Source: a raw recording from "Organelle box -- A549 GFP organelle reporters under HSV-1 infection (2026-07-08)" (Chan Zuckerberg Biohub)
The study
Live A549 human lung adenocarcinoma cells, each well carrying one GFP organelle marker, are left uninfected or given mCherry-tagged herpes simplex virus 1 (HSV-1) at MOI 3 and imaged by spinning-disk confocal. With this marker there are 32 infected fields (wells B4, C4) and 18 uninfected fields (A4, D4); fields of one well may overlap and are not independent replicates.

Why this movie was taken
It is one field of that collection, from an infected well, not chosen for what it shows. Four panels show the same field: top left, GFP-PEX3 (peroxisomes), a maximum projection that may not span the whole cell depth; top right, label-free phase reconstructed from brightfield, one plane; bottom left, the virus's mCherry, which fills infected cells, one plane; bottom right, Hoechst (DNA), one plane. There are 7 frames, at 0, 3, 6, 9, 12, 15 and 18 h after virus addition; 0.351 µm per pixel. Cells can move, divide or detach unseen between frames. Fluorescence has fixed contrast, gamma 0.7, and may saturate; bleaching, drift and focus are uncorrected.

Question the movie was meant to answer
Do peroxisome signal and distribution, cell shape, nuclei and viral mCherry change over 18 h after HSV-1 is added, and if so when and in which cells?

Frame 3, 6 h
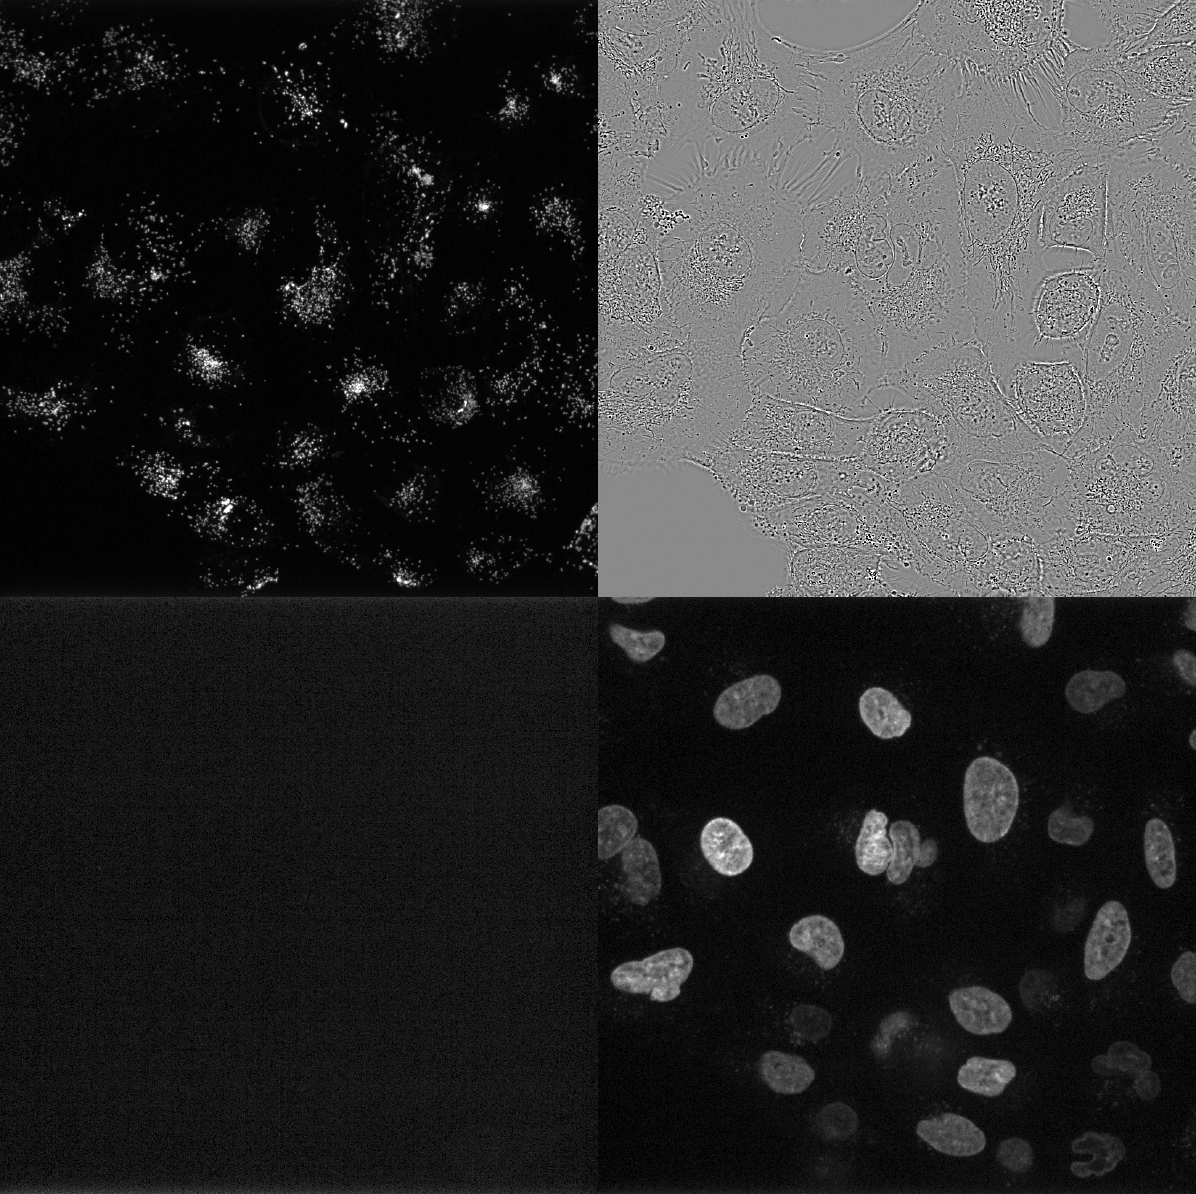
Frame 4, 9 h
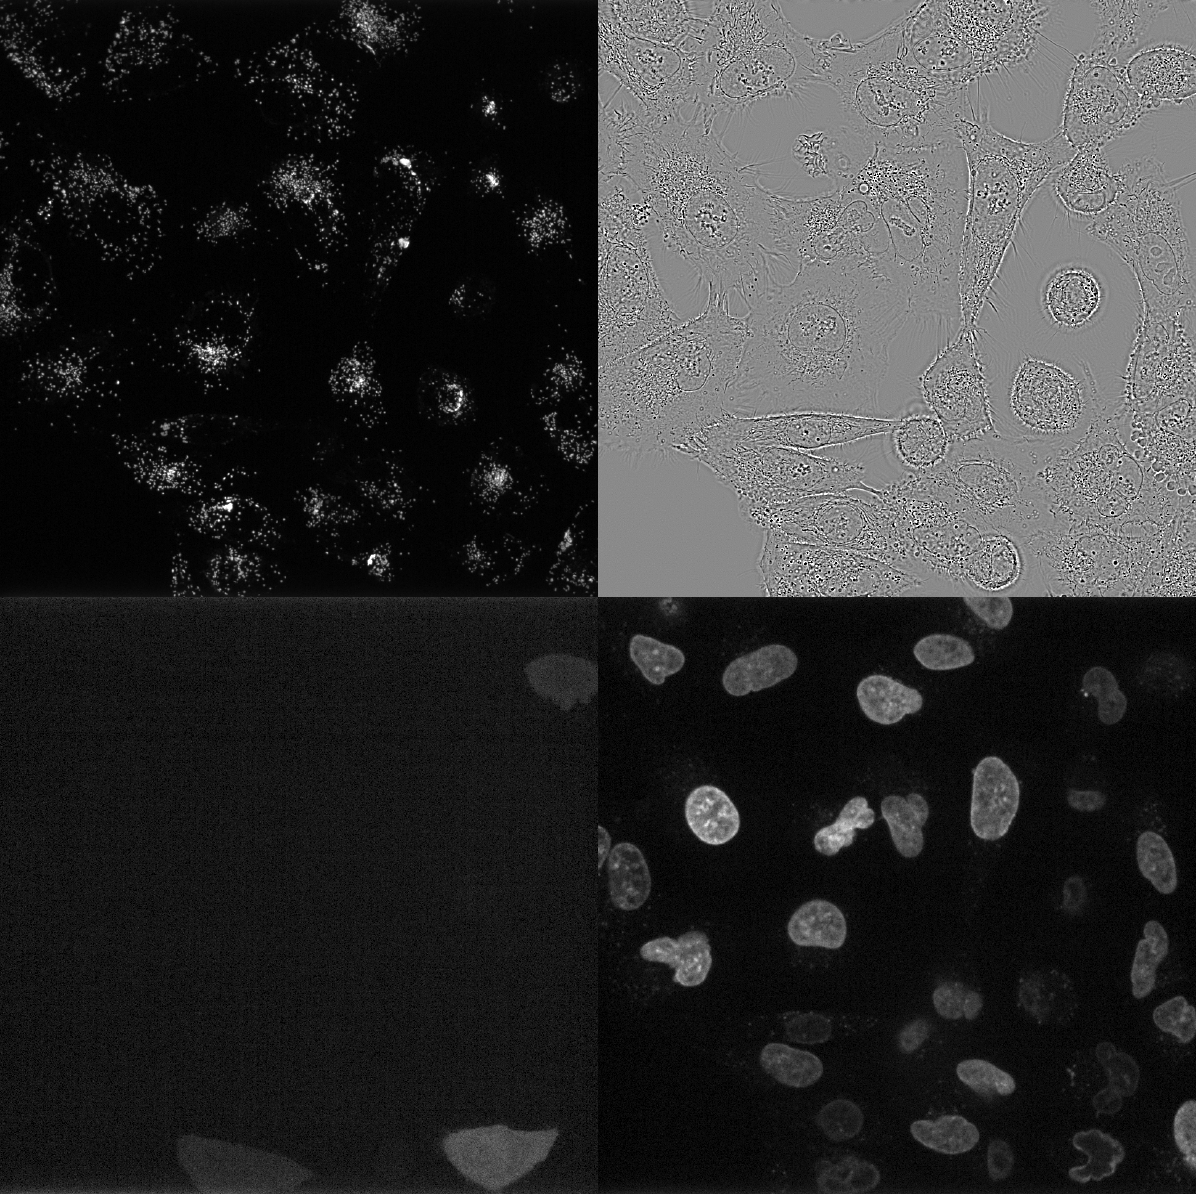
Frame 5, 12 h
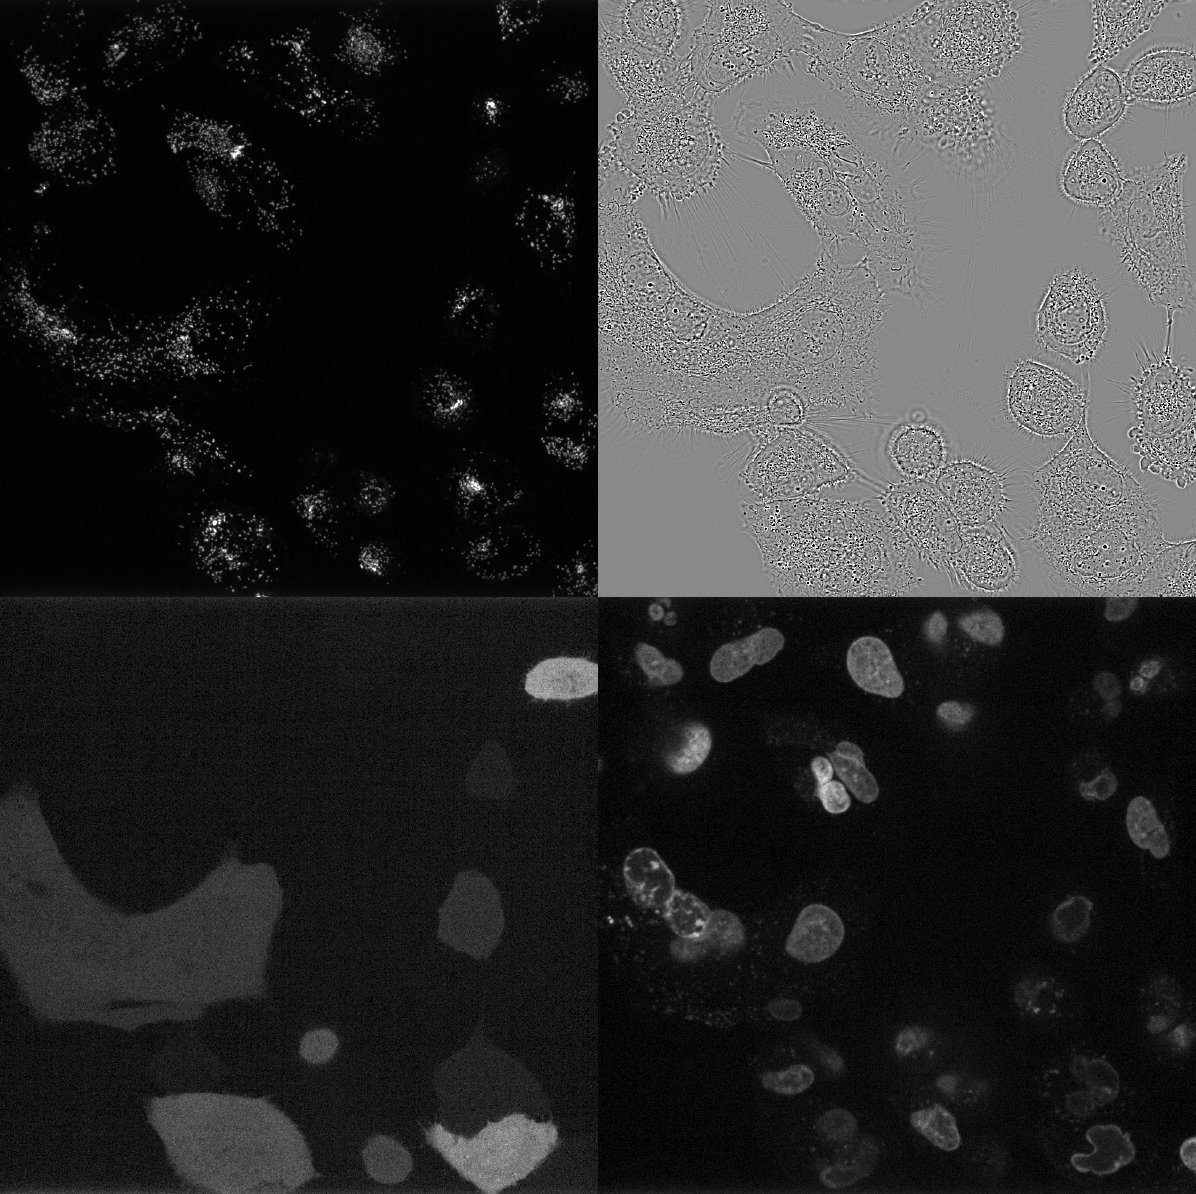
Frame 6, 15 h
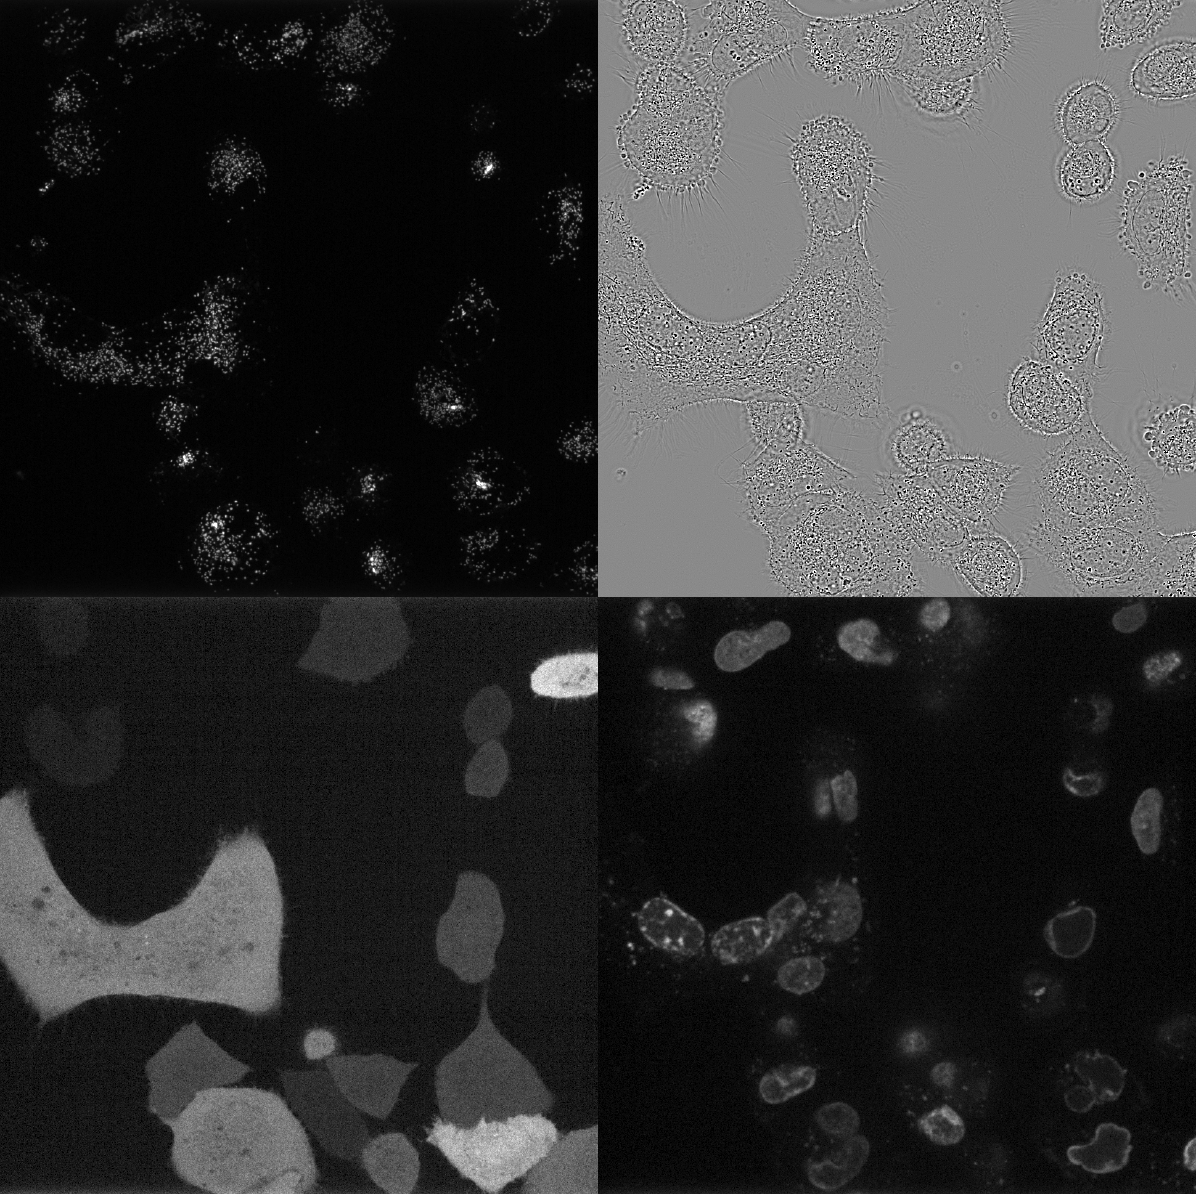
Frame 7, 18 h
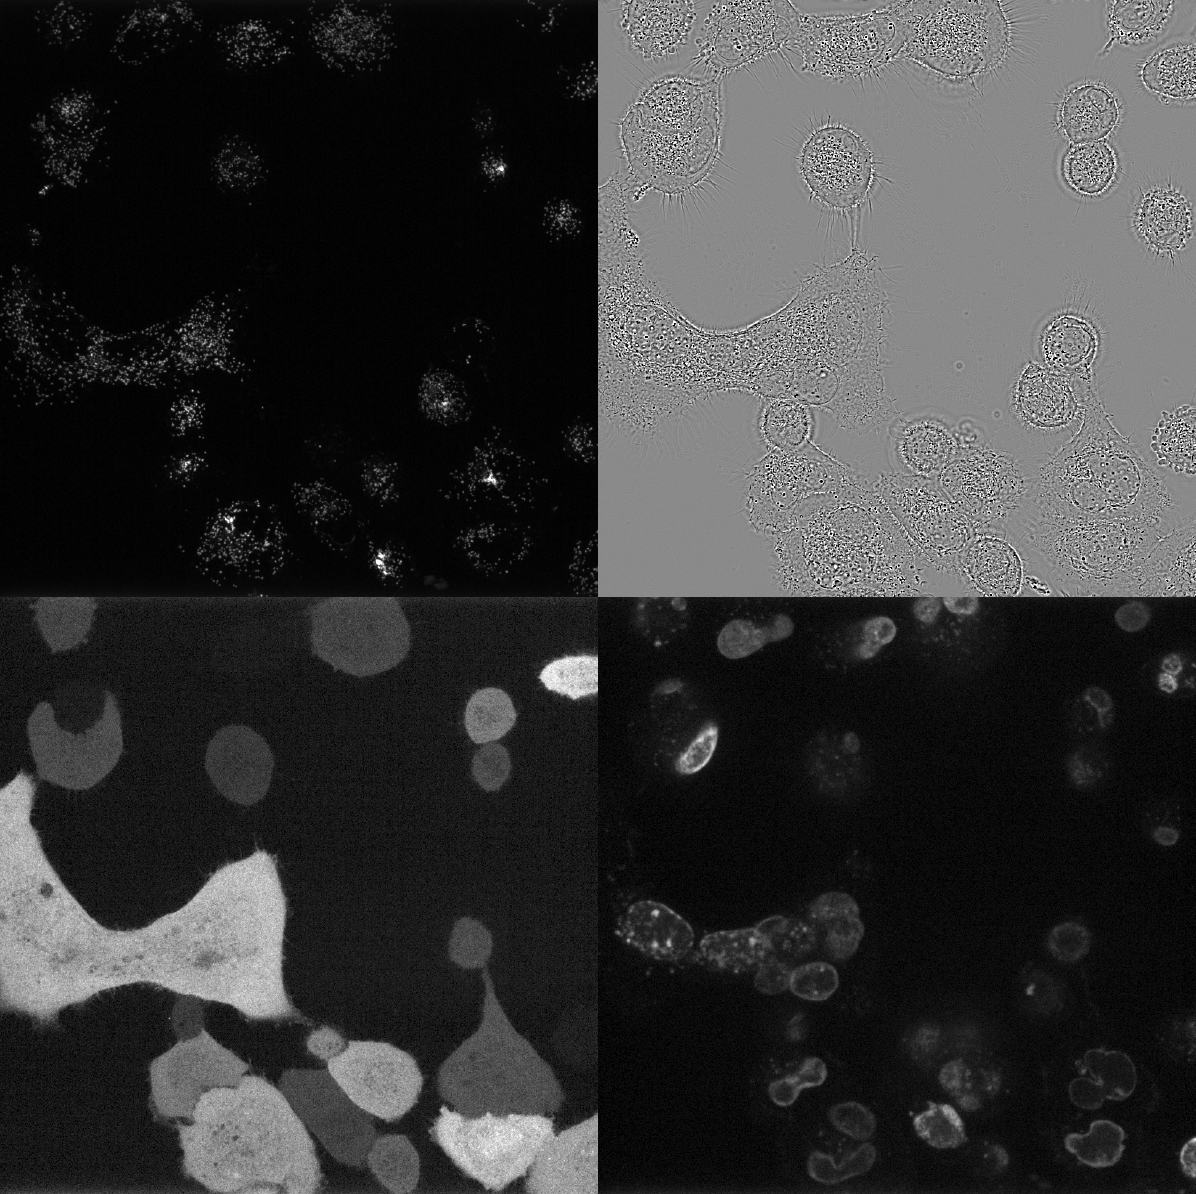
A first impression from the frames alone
A multinucleate mass appears while mCherry is still low, although fusion normally needs late viral glycoproteins. Seen: the cells contributing nuclei show no detectable mCherry at 9 h. At 12 h one dim, even signal with no internal border spans several of their nuclei, and by 15 h it has risen about fourfold almost uniformly. Known: HSV-1 cell fusion needs gB, gD and gH/gL, from new synthesis or, in fusion from without, from incoming virions. Inference: one advanced cell may have fused with several less advanced ones and had its reporter diluted, or fusion came early relative to the reporter. The paired nuclei already have strongly reorganised chromatin while the reporter is dim, which fits dilution. Tightly apposed cells infected in step remain possible.

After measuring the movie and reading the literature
Infected cells merge around when viral mCherry appears
In one traced event, at least three neighbouring lung cells with little or no viral signal 9 hours after herpes virus was added had, by 12 hours, apparently merged into one sheet with several nuclei, whose red signal was average for that time and then rose about fourfold throughout.

The deciding tests, a membrane label, bleaching across the mass or frames every 10-15 min, cannot be run here. Fusion is therefore inferred from one traced event, and its molecular cause is untested.

The first reader's observation holds. At 9 h phase shows at least three outlined bodies where the mass will be. Two have no measurable mCherry; the third, at the image edge, is at the detection limit. By 12 h the outlines are gone and one mCherry area of about 5,150 µm2 holds about five nuclei. Six points agree within 1.33-fold at 12 h and 1.16-fold at 15 h, while the level rises about fourfold. Nuclei cluster by 15-18 h.

Could separate cells look like this? At 12 h, levels within 1.35-fold occur in 2.6% of random triples of single-cell-sized regions, 1 of 48 local triples and 1 of 15 touching pairs. So cells infected in step are uncommon but real, and two border profiles across adjacent regions were as flat as the mass. I put fusion between 9 and 12 h at about 83%. mCherry is a single plane, so projection cannot make the sheet; peroxisome mingling comes from a projection and is weak support.

The two special inferences are weaker. 'Still low': the mass is at the 49th percentile of single-cell-sized regions at 12 h and the 87th at 18 h, so nothing looks diluted. One newly positive cell supplying the visible total would need over three times the largest such single-cell-sized total. Against this, A may be faintly positive at 9 h, a donor off the left edge is not excluded, and in field_C_4_5 a faint area and two dark neighbours reach one level by 12 h, though later internal edges there leave fusion open. 'Early for fusion': a published dual-reporter HSV-1 at MOI 3 shows late stages among cells within 3-8 h (PMC7948757), so fusion after 9 h is not early; rather the reporter is late compared with a CMV-driven mCherry virus in Vero cells (PMC5671993). Fusion by incoming virions is unlikely because outlines persist to 9 h.

Nuclei in the mass look different, A coarse and C smooth (by eye), which fits cells at different stages sharing a cytoplasm but does not prove it.

Large multinucleate sheets appear in 2 of 3 other infected movies, equivocally in the third, and not in the one uninfected movie; the outlined-then-joined sequence was traced only here. There is no source paper. The nearest opened paper is PMC12499918, where HSV-1 gK mutants fuse Vero cells on entry. What is left as new is a single A549 example of merging within 3 h of reporter onset, a caution against reading mCherry as a per-nucleus stage.

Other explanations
1. One advanced donor diluted into reporter-negative neighbours (about 15% as main source). For: nuclei differ inside the mass, A coarse and foci-rich at 12 h, C smooth (by eye); A marginally above background at 9 h; field_C_4_5 has a faint area whose dark neighbours reach the same level. Against: no clearly positive visible donor; the visible total at 12 h (393) is over three times the largest newly positive region of single-cell size (about 119; one larger, already multinucleate sheet reached about 228); level not below average. A donor beyond the left edge cannot be excluded. 2. Fusion from without by incoming virions (about 3%). Against: outlines persist to 9 h. 3. Tightly apposed cells infected in step (about 13%). For: level-matched neighbours occur, 1 of 15 touching pairs at 12 h and 6 of 78 at 15 h. Against: agreement in three frames, lost outlines, clustering nuclei. 4. Pre-existing multinucleate cell or division (about 3%). A and B have paired or lobed nuclei at 3 h, so five nuclei need not mean five cells; but A, B and C are outlined separately at 9 h. 5. Imaging artefact (under 3%). mCherry, Hoechst and phase are single planes, so projection cannot create the mCherry sheet; overlap of thin cells within optical thickness could hide a border. GFP is a projection, so peroxisome mingling alone is weak evidence. Frame reduction and median filtering blur fine borders; 3 h sampling hides the order of events. The dark gap and the differing levels of neighbours argue against haze or scaling.

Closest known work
Nearest opened: PMC12499918 (passages read): HSV-1 syncytial variants evolved in Vero cells; gK mutants form syncytia on entry even with the polymerase inhibitor foscarnet. Same: HSV-1 syncytia, and fusion possible without genome replication. Differs: Vero cells, known mutants, entry-mediated fusion; here outlines persist to 9 h and the strain is unknown. Left as new: one A549 example placing the merge within 3 h of reporter onset. PMC10892784 (passages read): strain ANG gB drives syncytia and fusion from without; mechanism assays, not time-lapse. PMC13556964 (passages read): review of syncytium-forming HSV-1; wild type can form syncytia under salubrinal. PMC3131258 (passages read): fusogenic HF-derived HSV-1 in oral carcinoma cells, scored at 48 h. PMC8472851 (passages read): review of gB, gH and gK control of fusion. PMC7948757 (passages read): ICP0/gC two-colour reporter, MOI 3, fibroblasts; all stages, including late ones, mixed at 3-8 h, which undercuts the idea that fusion at 9-12 h is early. PMC5671993 (passages read): CMV-promoter mCherry-NLS onset mostly at 100-300 min in Vero cells; onset here is later.

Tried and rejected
Donor search at 9 h with row-corrected background: A 0.0019 against an edge artefact up to 0.0010, inconclusive. First background patch partly overlapped a cell at 15-18 h, so 0-6 h baselines were used. The first chance test used a 1.16 limit (0.9% of random triples) that was too tight for the six-point spread and ignored neighbours; it was redone with a 1.35 limit, local triples and touching pairs. Border profiles cannot see level-matched borders. The total-signal test is a lower bound (mass leaves the frame; plane area is not volume). Regions in a well are not independent; some cells are split, and pools may include pieces of other syncytia; the a check and 30 pools include outlying fragments. Nuclear texture was not quantified. field_D_4_4 cannot test mCherry sharing.

